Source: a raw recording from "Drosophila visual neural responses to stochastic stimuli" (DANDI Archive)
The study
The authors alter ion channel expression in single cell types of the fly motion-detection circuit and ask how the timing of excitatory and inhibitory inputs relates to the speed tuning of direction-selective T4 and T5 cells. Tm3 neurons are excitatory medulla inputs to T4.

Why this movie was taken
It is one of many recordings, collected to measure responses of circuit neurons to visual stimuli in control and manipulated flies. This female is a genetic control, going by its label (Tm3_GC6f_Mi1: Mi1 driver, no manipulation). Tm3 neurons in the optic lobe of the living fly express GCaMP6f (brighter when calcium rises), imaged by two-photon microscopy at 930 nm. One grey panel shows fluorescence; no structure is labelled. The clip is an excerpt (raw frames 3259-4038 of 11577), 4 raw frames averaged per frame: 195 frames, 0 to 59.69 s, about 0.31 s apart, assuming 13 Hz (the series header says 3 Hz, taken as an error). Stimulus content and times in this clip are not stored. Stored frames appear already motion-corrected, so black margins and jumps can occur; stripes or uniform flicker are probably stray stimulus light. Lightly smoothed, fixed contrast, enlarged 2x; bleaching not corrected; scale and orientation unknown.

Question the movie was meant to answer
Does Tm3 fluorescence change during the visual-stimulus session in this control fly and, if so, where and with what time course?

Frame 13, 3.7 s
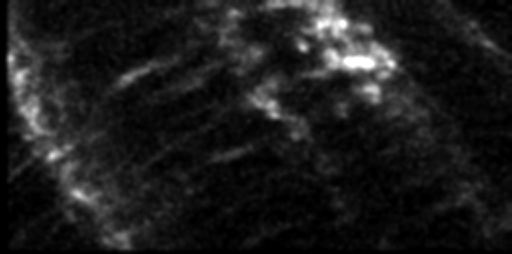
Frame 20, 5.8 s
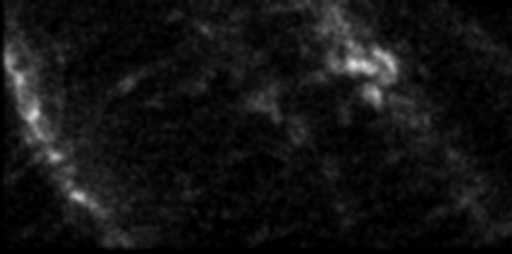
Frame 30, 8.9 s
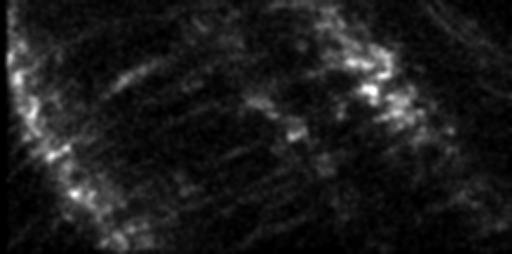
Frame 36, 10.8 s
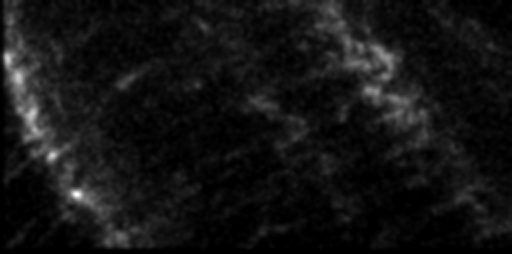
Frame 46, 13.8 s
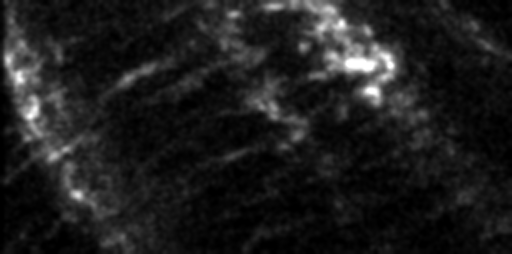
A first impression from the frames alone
Two neighbouring groups of Tm3 columns exchange the lead about every 5 s on a 10 s cycle. Seen: upper arbors take over near 3.7, 13.8, 24.0, 34, 44.0 and 54.5 s, and lower arbors near 8.6, 18.5, 28.9, 39.1, 49 and 59 s. Neighbours within one layer change in opposite directions, which bleaching or uniform stray light cannot produce. Known: Tm3 is a retinotopic ON cell. Inference: a repeating patterned stimulus drives two patches of visual space in turn. A rhythmic tilt of the tissue is the main rival.

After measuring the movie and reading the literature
Neighbouring fly vision columns alternate with the stimulus
In one live fly, two neighbouring sets of the same visual neuron brighten in turn every five seconds; the probable but untested cause is a visual stimulus switching on and off that drives one set directly, while the set beside it brightens briefly at each switch-off.

Tm3 cells are retinotopic: each column looks at one patch of visual space (established). The first reader saw two neighbouring groups of Tm3 arbors taking turns, and the pixels bear this out in 13 of 13 half-cycles of one fly. The rhythm is far stronger than slow noise gives: 0.86 against at most 0.59 in 2,000 surrogates. The border runs parallel to the neurites, with 244 blocks to 2 on one side and 1 to 197 on the other, though I drew the line after seeing the map.

The halves are not mirror images. At each of 6 A onsets the upper group rises and then decays; the last rise is weak. In B the lower group stays raised and fluctuates differently each cycle. At short times the groups fluctuate together, so 'exchange of lead' describes only the 5 s envelope.

Cause is untested: no stimulus log, receptive-field map, stimulus-free control or inert marker exists here. I infer an irregular stimulus alternating with a weak or blank screen, with upper columns at or beyond the stimulus edge. In 3 of 5 other flies most tissue is active for 5 s and quiet for 5 s, and a fourth is weaker. Three controls share a phase at a 132.0-frame cycle. Against this, the match is lost at 131.6, the slowpoke-RNAi fly is in antiphase and rec_15983256 is off phase, and rec_15982305 does not show the plain/irregular contrast. Two stimuli in turn, the first reader's reading, remains a serious rival. The reversal itself repeats in 0 of 5 other movies.

Could processing have produced it? Registration: the unregistered frames give the same fit, 0.856, though stored frames were already corrected by the depositors. Averaging four raw frames blurs events below 0.3 s and could alias fast flicker, but aliasing of whole-field light would not give opposite signs in adjacent columns. Fixed contrast and little saturation cannot make the reversal. The excerpt limits the count to six cycles, covers about 7% of the recording and leaves persistence unknown. Local tilt was argued against by shift and sharpness regression, not excluded by a marker.

Nearest opened paper: PMC8967382, where opposite-polarity lamina regions are attributed to off-screen receptive fields. Left as new is the Tm3 example with a sharp column border, in one fly. The source paper could not be read. Verdict: real pattern, probably stimulus-locked, mechanism open, a new case of a known kind.

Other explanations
1) Two screen locations or two stimulus types in turn (first reader's reading): about 28%. For: lower group stays at its floor throughout A; the RNAi fly's bright half coincides with A at P=132.0. Against: A activity is a repeatable decaying transient rather than sustained irregular drive; most tissue in 3 of 5 other flies is quiet for one half. Not excluded without the stimulus log.
2) Tissue tilt or focus rhythm: about 3%. For: some small local-shift correlations (up to -0.48, sub-0.1 px axis; -0.31). Against: fit 0.842 after regressing shift and sharpness. Decisive red-marker test not available.
3) Intrinsic oscillation: about 3%. Against: strict switching near 5.1 s in 5 of 6 movies. No stimulus-free recording.
4) Stray light, bleaching, display or processing: under 1% (see full report).

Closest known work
Nearest: PMC8967382 (opened): in L1-L3 calcium imaging a minority of ROIs responded with opposite polarity, stated to have receptive fields outside the stimulation screen (citing Fisher 2015 and Freifeld 2013, which I did not open) and discarded. Same: opposite-sign cells of one type, explained by position relative to the screen. Differs: lamina cells and a luminance staircase. Left as new here: Tm3, two adjacent column groups with a sharp border across tiers, in one fly.
PMC8371135 (opened): a few Tm9 cells respond oppositely to OFF flashes, likely off-screen. Same kind, different cell.
PMC12672718 (opened): Tm3 as transient ON cell with a receptive field over several columns; pronounced antagonistic surround named for L3 and Mi4, not Tm3. Fits the transient; does not by itself support a strong Tm3 surround.
PMC13211874 (opened): C2 may help set centre-surround in lamina and medulla cells; Mi1 ON transient.
PMC6884396 (opened): not relevant.

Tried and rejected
- Apparent antiphase in several other movies after subtracting the frame mean: in absolute signal 0 blocks exceed r=0.3 in the opposite direction in rec_15982305, rec_15982461 and rec_15983377. Rejected as a by-product of subtraction.
- rec_15983256 has 34 opposite blocks in a strip parallel to the layers; bottom-strip displacement correlates 0.49 with the cycle. Not counted; motion or layer effect unresolved.
- Travelling wave: the kymograph shows a step at the border. A mixture of the two groups predicts the border ROIs only in part (cross-validated R2 0.61 and 0.53), so border columns also have activity of their own and a local sequence there is not excluded.
- Failed scripts: checks, rerun as 20 and 25.

